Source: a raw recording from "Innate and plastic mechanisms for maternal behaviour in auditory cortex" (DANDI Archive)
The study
Isolated mouse pups emit ultrasonic distress calls, and virgin females can learn to retrieve pups while co-housed with a mother and litter. The authors imaged calcium in excitatory or inhibitory neurons of female auditory cortex during pure tones, pup calls and calls morphed in tempo, to ask how responses to calls depend on experience with pups.

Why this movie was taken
It is one of many raw recordings and was not chosen for what it shows. Mouse NV119 (C57BL/6) is a pup-naive virgin female, never co-housed, a control for hearing calls under the microscope on three consecutive days; this is day 3. Tempo-morphed pup calls (changed interval between syllables) were played; the file label contains 71b, listed as a prototype call. Sound times are not stored. One grey panel shows in vivo two-photon imaging of a calcium indicator (type not recorded) in excitatory neurons; a cell brightens as calcium rises with firing. The 59 s excerpt (raw frames 1590-1823 of 2020) has about 0.26 s per frame. A 3-frame running mean (0.8 s) and slight spatial smoothing blur brief events. Contrast is fixed; motion and bleaching are uncorrected. Scale is unknown; the picture may be rotated or mirrored.

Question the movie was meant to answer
Do excitatory neurons change brightness while morphed calls are played, and if so which ones, when and how strongly?

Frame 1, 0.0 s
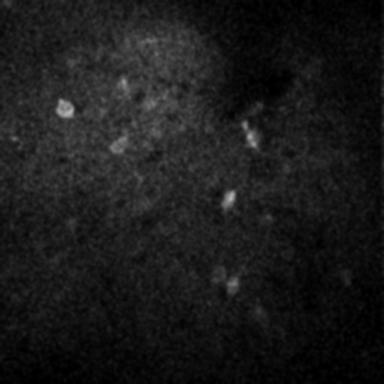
Excitatory neurons of the auditory cortex receive sound-driven input from the thalamus and from neighbouring cortical cells, while local inhibitory neurons, not labelled here, limit when and how strongly they fire. Each spike lets calcium in through voltage-gated channels. The indicator binds it and brightens within a fraction of a second, then typically dims over about a second or more as calcium is pumped out. Morphed calls change the interval between syllables, so they test whether these cells are sensitive to call tempo, here in a female whose only known exposure to pup calls is under the microscope.

At this moment the population looks sparse: fewer than ten cell bodies stand out from a dim neuropil haze, which is probably the pooled signal of many fine dendrites and axons. The brightest rounded soma has a somewhat brighter rim, as expected if indicator is largely kept out of the nucleus, while its oblique neighbour and a close pair farther away are fainter. The tapering bright profile beside the large dark zone may be a soma with a thick process; an elongated cell right at the edge of that zone is barely visible. The zone is probably the shadow of an overlying blood vessel. One frame cannot separate recent firing from high indicator content or resting calcium, so bright cells are not yet responders.

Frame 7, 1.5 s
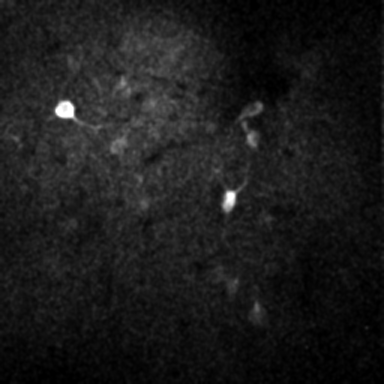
Several excitatory neurons fire in near succession while neighbours stay quiet, so calcium rises in selected cells rather than across the tissue. The round soma begins to brighten at about 0.8 s and is near its maximum by 1.3 s, probably driven by a burst of spikes. Its thin process brightens with it; if this is a dendrite, spikes spreading back from the soma probably opened calcium channels along it.

The central neuron dims slightly, then rises steeply from about 1.0 s to the display ceiling by 1.5 s and also reveals a process. The triangular soma beyond the close pair brightens modestly in step with the round cell. From about 1.3 s the barely visible elongated cell at the edge of the dark zone starts to light up and is still climbing at 1.5 s. Their stagger, blurred by averaging, could reflect different inputs or spike timing. The tapering neuron and the brighter pair member lose calcium meanwhile, and the oblique neighbour hardly changes, so a brightness artefact across the whole field is unlikely, though a small focus shift could contribute to the weaker changes. A shared call could drive this group, but so could spontaneous activity.

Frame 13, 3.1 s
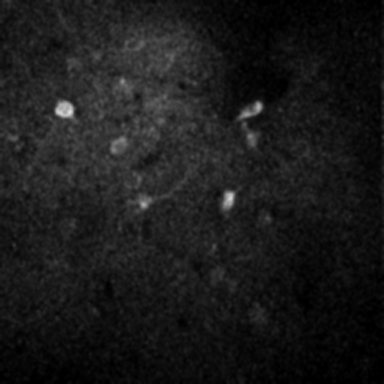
Activity passes from the first group of neurons to others: calcium falls in the early responders while a nearly silent cell fires. The round soma and the central neuron dim steadily, probably as spiking drops and calcium is pumped out. Their thin processes fade into the haze before their somata, as expected if small-volume dendrites clear calcium faster, though their weaker signal would also vanish first.

From about 1.8 s a small soma between these two cells brightens together with a long process, and by 2.3–2.6 s several more processes radiate from it. It is already fading by 3.1 s. Such brief filling of the whole arbor fits a spike burst spreading back into dendrites, although a slight focus shift could help expose them. The elongated cell beside the dark zone, which had only begun to rise, peaks at about 2.2 s and is still well raised at 3.1 s, while its tapering neighbour keeps dimming. These later cells may follow a later syllable, slower circuit input or spontaneous firing.

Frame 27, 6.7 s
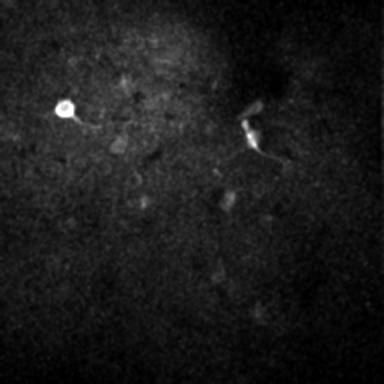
The population falls quiet for about two seconds, then two neurons fire half a second apart: the tapering neuron, which had only dimmed until now, and the round cell from the first episode. Until about 5.4 s no soma clearly brightens. Calcium drains from the round soma, the central neuron, the small soma with its long process and the elongated cell, consistent with little spiking and ongoing calcium removal.

Between 5.4 and 6.1 s the tapering neuron brightens sharply and calcium fills processes at both ends, suggesting a spike burst spreading back into its dendrites. The round soma follows between 6.1 and 6.7 s, its process lighting up while a dimmer centre persists, probably the nucleus. In the first episode the round soma fired without the tapering cell, so it does not depend on it; separate inputs or shared drive that recruits changing subsets are likelier. The central and elongated cells stay low, arguing against a focus shift and showing that the active group changes. A repeated call could recruit this pair, but two episodes without sound times cannot exclude spontaneous firing.

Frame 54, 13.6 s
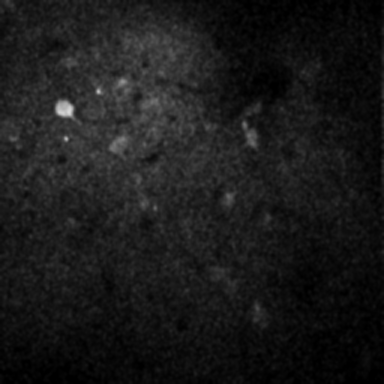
The two neurons from the last episode wind down, and the round soma then fires again with weaker partners. The tapering neuron loses calcium slowly from about 7.7 s, its long process fading first, and keeps dimming to 13.6 s. The round soma stays at the display ceiling until about 9.5 s, longer than one brief burst would usually explain, so it probably kept spiking, although a large calcium load also clears slowly. The triangular soma brightens during this plateau, near 8 s.

The round cell is dimmest at about 10.8 s, then climbs to 12.8 s as its process reappears, which suggests a smaller burst. The central and triangular neurons rise modestly at 11–12 s, just before it peaks, while the tapering cell does not take part. The round and tapering cells are therefore not a fixed pair, and some drive may be shared with the other two.

Two compact spots near the round soma show at about 8.2 s, weaken and return together at 13.6 s, and short neurite segments brighten at 11.3–11.8 s. These could be local calcium signals in dendrites or axonal boutons, but spots that come and go together also fit slight focus shifts. Most other somata stay near baseline, so activity remains sparse.

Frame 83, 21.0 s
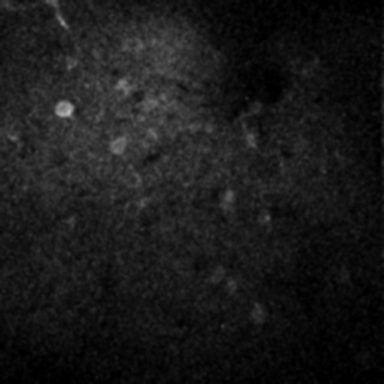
The round neuron keeps firing in separate bouts, and two distant cells rise with it while most labelled neurons stay near baseline. Its calcium falls by about 15.3 s, rises slightly around 16 s, falls again to about 18 s, then climbs steeply to a peak near 18.9 s and is already declining by 19.7 s. The last rise needs fresh calcium entry, probably from a short spike burst. Its oblique neighbour changes little, so a general brightness shift is unlikely.

The triangular soma and the brighter member of the close pair brighten at 15–16 s, and again at about 18.5 s, when the pair member rises in step with the round cell. These cells lie far apart, so their repeated agreement points to a shared input, from calls or spontaneous circuit activity, rather than to the round cell firing purely on its own. Both have faded by 21.0 s.

A neurite at the field's edge lights up from about 19 s, is brightest near 20.5 s and remains visible at 21.0 s. Calcium probably fills a dendrite of a neuron outside the field, although a focus shift could expose it. The compact spots seen at 13.6 s are gone by 14.8 s.

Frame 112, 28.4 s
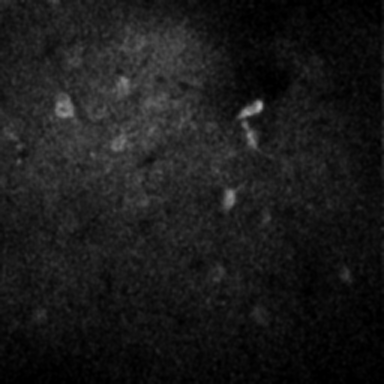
Firing returns in staggered waves, with members of earlier episodes joined by distant cells. The round soma's calcium drains to near baseline by 25.9 s, and the neurite at the field's edge fades too, as expected once spiking stops. Meanwhile the elongated cell fires first, between 21.3 and 22.0 s, and a distant soma brightens faintly with it.

The elongated cell rises again from 24.6 s, and the tapering neuron brightens sharply between 24.9 and 25.9 s with processes filled at both ends, probably by a spike burst spreading into its dendrites; it is declining by 26.4 s. Near 27 s a broader group follows: the elongated cell climbs to its own peak at about 27.6 s, the round soma and two distant somata rise almost together, and the central neuron follows by 28.2 s. The tapering cell again precedes the round cell, now by about two seconds instead of half a second. Recurring members without a fixed interval suggest shared drive or loosely coupled inputs rather than a fixed relay; a call or a spontaneous active period could do this.

A short neurite near the round soma flashes at about 25.5 s and is gone by 27.1 s, probably a brief calcium signal in a dendrite or axon, although it lies where a compact spot appeared earlier, so a focus shift could contribute.

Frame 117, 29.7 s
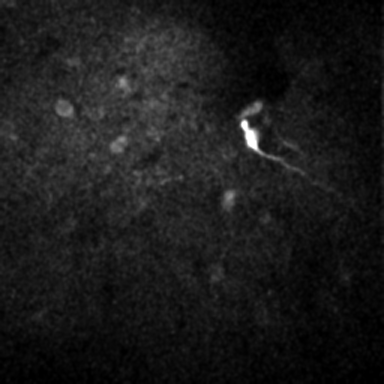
The tapering neuron fires again, about four seconds after its last burst, while the other members of its group fall silent. Its calcium climbs steeply from 28.7 s to 29.2 s and is still high at 29.7 s, which suggests a run of many spikes. Its soma and thick stub now reach the display ceiling, so the true peak is hidden. The long process becomes visible progressively farther from the soma. Back-propagating spikes travel in milliseconds, so this is probably calcium building up along a dendrite until its faint distal part exceeds the haze. A parallel neurite appearing from 29.2 s could be another branch.

Meanwhile calcium falls in the elongated, central and round neurons, so the strongest firing is now confined to one cell, and shared drive alone does not explain it. The round soma's dark centre also fills in as its process vanishes, suggesting a slight focus shift that may contribute to the dimming, but hardly to so large a rise in the tapering cell.

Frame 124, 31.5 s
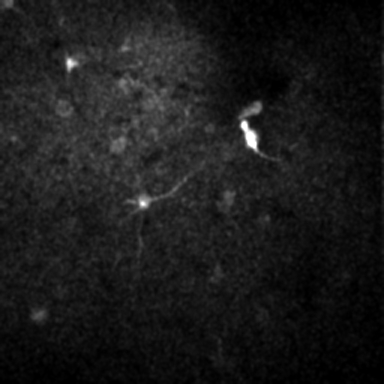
Firing spreads to other cells, as a nearly silent small soma, apparently the one that fired late in the first episode, is recruited again. It emerges by 30.7 s and brightens through 31.5 s with its long process and several shorter ones, probably because spikes are spreading back into its dendrites. The temporal averaging would turn even an abrupt onset into a ramp like this. A distant soma, which had risen weakly near 22 and 27 s, brightens more strongly between about 29.9 and 30.7 s, then levels off; the elongated cell recovers slightly over the same half second. An angular soma near the round one, quiet until now, rises steeply after 31.0 s. Staggered onsets fit separate or loosely shared inputs, call-driven or spontaneous.

The tapering neuron's soma stays at the display ceiling, so continued spiking cannot be told from slow calcium clearance. Its process fades from the far end inward, as expected if thin dendrites clear calcium faster. However, the round and central somata and the oblique neighbour dim too, so a focus shift probably contributes, though it hardly explains the strongest new signals.

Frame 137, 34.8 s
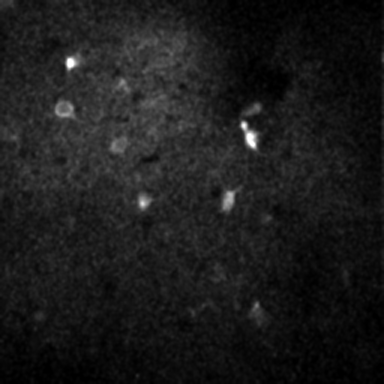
The recently recruited cells wind down, and three members of the first episode, the central, round and triangular neurons, fire again. The angular soma climbs to the display ceiling by 32.0 s, with a process briefly visible above it, then declines slowly. The small soma's arbor is still filled at 32.0 s but almost gone by 33.3 s, while its soma stays bright, as expected if thin dendrites clear calcium faster. The tapering neuron's process is lost by 34.8 s, and the distant soma fades too.

The central neuron brightens by 33.3 s, dips by 34.3 s and rises again by 34.8 s, probably two bouts of spiking. In that last half second the round soma's rim brightens abruptly and the triangular soma emerges. Their near-coincidence suggests shared drive, from a call or spontaneous circuit activity. The small soma's changed outline and a sharper dark gap nearby suggest some focus shift, but the oblique neighbour's steadiness makes that alone an unlikely cause.

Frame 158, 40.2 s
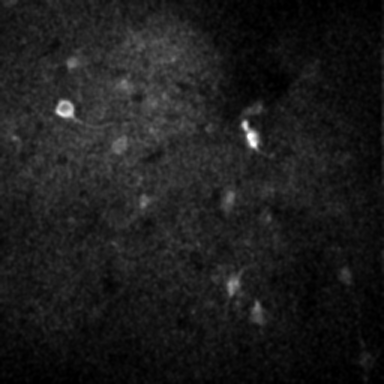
Activity in the last group peaks at about 35.3 s and subsides, the elongated cell fires alone, and then a partly different set of neurons fires almost together. The angular, small and central neurons lose calcium gradually through 39.4 s, as expected when clearance outpaces entry. The elongated cell brightens between 36.3 and 36.9 s without clear somatic partners, then fades. The round soma also sinks close to its oblique neighbour's level.

The tapering neuron leads the joint episode: its dimming soma brightens again and its long process refills between 38.4 and 39.4 s. By 40.2 s the round soma's rim is bright and its long curved process filled, probably by back-propagating spikes. The brighter member of the close pair, quiet for about twenty seconds, lights up with its processes, its triangular neighbour brightens again, and two distant somata emerge faintly. Such widely spaced, near-simultaneous recruitment points to shared drive, from a call or a spontaneous active period. The tissue shifts slightly at about 39 s, so a movement of the animal may accompany the episode. The oblique neighbour stays steady and the central neuron keeps dimming, arguing against a general brightness change, though slight refocusing could help expose the faintest cells.

A spot at 36.6 s and a short neurite at 37.4 s not far from the round soma are gone by 38.4 s: possibly local calcium, possibly focus.

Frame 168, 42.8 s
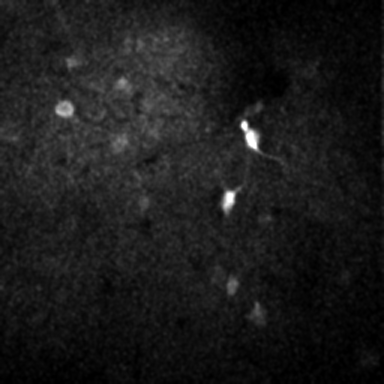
The widely recruited group falls quiet except for the tapering neuron, and about two seconds later the central neuron fires strongly, joined by the round and triangular cells. Calcium first drains from the round soma, whose process is lost by 40.7 s, and from the triangular neuron, the pair member beside it and the distant soma that flared with them. The tapering neuron instead keeps gaining calcium until about 41.5 s, its long process filling farther out, so it probably went on spiking, although its soma is at the display ceiling.

The central neuron stays dim through 41.5 s, then jumps to the display ceiling by 42.2 s, probably through a spike burst spreading back into the process that lights up with it. That process curves toward the tapering neuron and is fading by 42.8 s while the soma stays bright. In the same half second the round soma regains a bright rim and the triangular soma rises again. These three cells also rose together around 1 and 35 s, which favours a shared input over the central neuron being driven by the nearby tapering cell, though a synapse cannot be judged from proximity. A second call or syllable, slower circuit input or spontaneous firing could explain the delay. A focus shift could help expose the process, but hardly causes so large a somatic rise.

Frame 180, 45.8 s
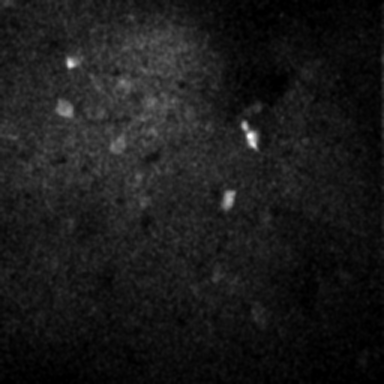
The two strongly active neurons wind down while one previously quiet cell fires. Calcium falls in the central and tapering neurons, whose processes are lost by about 44.8 s while their somata are still bright. This fits reduced spiking and faster clearance in thin dendrites, although the tapering soma had been at the display ceiling, so its decline may have begun unseen.

The angular soma near the round one, apparently the cell that fired around 31–32 s, starts to brighten by 43.8 s, is near its peak at 44.3–44.8 s and then slowly dims, probably after a short spike burst. A neurite segment nearby brightens by 44.8 s and fades, perhaps a local dendritic or axonal calcium signal.

From about 44.3 s the round soma loses its dark centre, a faint soma gains a clearer rim and the close pair fades, so a focus shift probably contributes. It could explain the neurite, but less easily the angular cell's large rise. With no clear partner, this firing gives little support for shared, call-driven recruitment.

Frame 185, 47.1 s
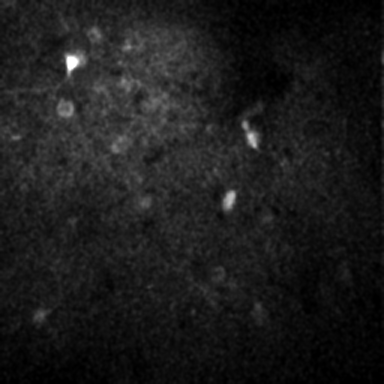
The angular neuron fires again, about two seconds after its last bout and more strongly, so its earlier dimming was a pause. Its calcium climbs from about 46.1 s and reaches the display ceiling by 46.3–46.6 s, hiding the true peak, while a stub and then a thin process extend from the soma toward the round cell. Spikes are probably spreading back into a dendrite. The round soma does not brighten with it.

A distant soma emerges with a short process by 46.6 s. It is the one that rose about a second before the angular cell near 30–31 s, so the two may share drive, from a call or spontaneous activity. A faint ring-shaped soma close to the angular cell also rises sharply from 46.3 s and is fading within about a second; it was not seen in the earlier bout, so it may be a newly recruited neuron. The tapering neuron keeps clearing calcium, and the central neuron brightens slightly.

Faint neurites around the angular cell light up where they did in its bout near 32 s. They may belong to its arbor or to cells active with it, although the same small depth shift on both occasions would look similar. Neither explanation by focus easily accounts for the angular cell's large rise.

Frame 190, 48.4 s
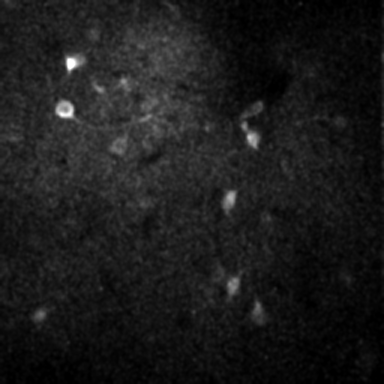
The round neuron fires again, and two distant neurons that joined it around 40 s, the triangular cell and the pair member beside it, are recruited with it. Calcium in the round soma's rim climbs from 47.4 s and is near its peak by 47.9–48.1 s, while its long curved process fills, probably through back-propagating spikes. The pair member emerges by 47.9 s and keeps brightening, and the triangular cell rises more modestly. This widely separated trio returns after about eight seconds, having also risen around 16 and 18.5 s, which strengthens the case for shared drive, from a call or recurring spontaneous activity.

Membership is still flexible: the tapering neuron, active with them last time, stays near its earlier level, and the angular cell slowly dims, though display saturation hides part of its decline. The elongated cell brightens slightly by 48.4 s.

A short neurite appears near the round cell as a faint ring-shaped soma and another neurite fade, so refocusing may contribute. It does not easily explain the round cell's large rise, and a bright rim around a dimmer centre is what fresh calcium in the cytoplasm around the nucleus should give.

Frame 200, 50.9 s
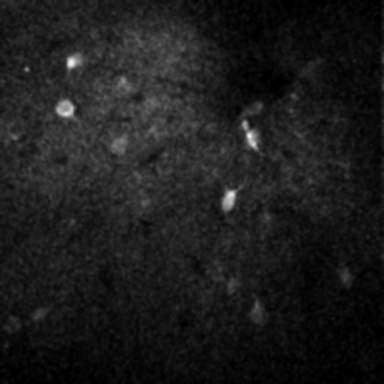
Activity in the recent trio subsides, and about two seconds later the central and tapering neurons begin firing again, with a smaller rise in the round cell. The pair member that fired with the triangular cell steadily loses its calcium signal and is close to the haze by 50.4 s. The triangular cell dims less, and the round cell loses its long process before its soma fades much, as expected if thin dendrites clear calcium faster.

The central neuron dims slightly until about 49.2 s, then climbs from 49.7–50.2 s, and its process appears by 50.4 s. The tapering neuron dims until 50.4 s, then brightens sharply by 50.9 s with its lower process filled. Spikes are probably spreading back into both dendrites. Around 41–42 s the tapering cell led instead, which favours loosely shared drive over one cell relaying to the other.

The round soma, dimmest at about 50.2 s with its centre filled in, brightens modestly as the central neuron climbs. A distant soma that took part around 40 s also emerges from about 50.2 s. The elongated cell fades. The tissue shifts slightly at about 50 s, so some refocusing probably contributes, especially to the scattered neurites.

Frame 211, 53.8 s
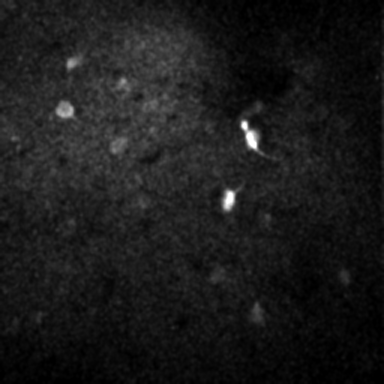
The tapering neuron completes a strong bout, and the central neuron fires a second time about a second later, joined more weakly by the round and triangular cells. Calcium takes the tapering soma to the display ceiling by 51.5 s and fills its long lower process, probably through spikes spreading back into a dendrite. That process stays visible to 53.3 s, suggesting continued firing, and has shortened by 53.8 s.

The central neuron dims until 52.2 s, then climbs past its earlier level to the ceiling by 53.3 s, so this is fresh calcium entry. The round cell's rim and process brighten at 52.7 s, then fade; the triangular soma and a distant soma rise with it. A similar order, tapering first and then the central and round cells, occurred around 25–28 s, but the central cell's earlier bout here preceded the tapering cell's, so loosely shared drive remains likelier than a relay. The pair member that fired with the round and triangular cells around 48 s stays silent, so this input, if shared, does not always recruit it.

The angular neuron keeps clearing calcium. The round soma's dark centre sharpens and blurs again, which may be focus or cytoplasmic calcium rising and falling around the nucleus; the simultaneous triangular rise makes a real burst more likely.

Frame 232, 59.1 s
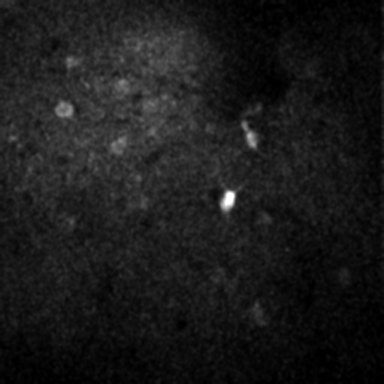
The central neuron fires a third strong bout about four seconds after its last one, this time without the tapering neuron. Its calcium falls until about 55.3 s, creeps up, then reaches the display ceiling by 57.3 s and stays high at 58.4 s, so this is fresh entry, probably from a run of spikes. Its curved process brightens at 57.3 s and a second, longer neurite toward the tapering cell is visible at 58.4 s. Both have nearly faded by 59.1 s while the soma stays bright, as expected if thin dendrites clear calcium faster, though slight refocusing could help expose them.

The tapering neuron dims steadily throughout, losing its lower process, so the central cell does not need it as a partner or reliably drive it. The round cell brightens modestly at 54.6–55.3 s, while the central cell is still dimming, and again around 57.3 s as the central cell climbs; the triangular cell now fades. The angular cell keeps clearing calcium.

Over the minute, a few cells fire repeatedly in combinations that change, though the round and triangular cells often rise together. Without sound times, call-driven and spontaneous activity remain inseparable.

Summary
Excitatory auditory cortical neurons integrate thalamic and local input; spikes admit calcium, which the indicator reports before cells clear it. Here activity was sparse: about a dozen somata brightened, mostly at different times, while the oblique neighbour of the round cell changed little. The round, central and triangular neurons fired within the first episode (about 0.8–1.3 s), followed by the elongated cell and a small soma with a filled arbor (2–2.6 s). The round cell then fired repeatedly, most strongly at about 6–9 and 18–19 s. The tapering neuron, silent at first, fired around 6, 25, 29, 39 and 51 s, the angular cell around 32, 44 and 46 s, and the central cell around 35, 42, 50, 53 and 57 s. Processes often filled during bouts, probably through back-propagating spikes, and faded before their somata. Somatic signals took about 1.5–5 s to halve, slower than the roughly 0.4–1.8 s reported for GCaMP6s in mouse cortex (PMC4177405), which suggests prolonged spiking or slow clearance, so bouts overlap. Partners and order kept changing, but some cells tended to rise together, which fits loosely shared drive better than a fixed relay or wholly independent firing. Circuit connections were not tested and slight focus shifts complicate weak changes.

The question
Partly. Some excitatory neurons clearly change brightness during this recording, but nothing shows that calls cause it. The strongest changes are in the round cell (at the ceiling near 1.5 and 7–9 s, close to its oblique neighbour's level by 26–33 s), the tapering cell (near baseline at 24 s, at the ceiling from 29 s), the angular cell (flat until 31 s, at the ceiling near 32 and 47 s) and the central cell (faint at 17–27 s, at the ceiling near 1.5, 42, 53 and 57–59 s). Above their surroundings they rose at least 7 to 12 times over their quiet levels; the true peaks are hidden because the somata saturate the display. Timing is known to within about a second. Changing membership does not by itself argue against calls, because repeats of one sound are known to activate differing ensembles in auditory cortex (PMC12685297), and sparse activity is expected there (PMC2214813, awake rats). Without sound times, call responses, tempo preference and spontaneous firing cannot be separated, and one naive animal cannot show an effect of experience.

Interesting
1. The round cell, the triangular cell and the brighter member of the close pair rose together near 16, 18.5, 40 and 48 s. The round and triangular cells agreed more often than time-shifted copies of their traces, and did so again in another recording of the same field that day; so did the triangular cell and the pair member, but not the round cell and the pair member. They may share an input or belong to one ensemble. Confidence is moderate that two of these links are real, low for the cause. Test: align their bouts to sound times and compare with silent periods.

2. The central neuron fired strongly at 1.5 s, was nearly silent from about 6 to 27 s apart from a small rise near 11–12 s, and had its densest run of strong bouts after 42 s. This could reflect a change in arousal, stimulus or excitability. I am fairly sure of the change, not of its cause; slow focus drift could contribute. Test: track pupil and running, correct for depth using a structural marker, and align to stimulus order.

3. Compact spots and short neurites appeared near the round cell, several times at much the same place (about 8, 13.6, 25.5 and 48 s), without one consistently active parent soma. They could be local dendritic or bouton calcium signals. Confidence is low, because a fixed structure moving in and out of focus would look the same. Test: faster volumetric imaging with a calcium-insensitive second label.

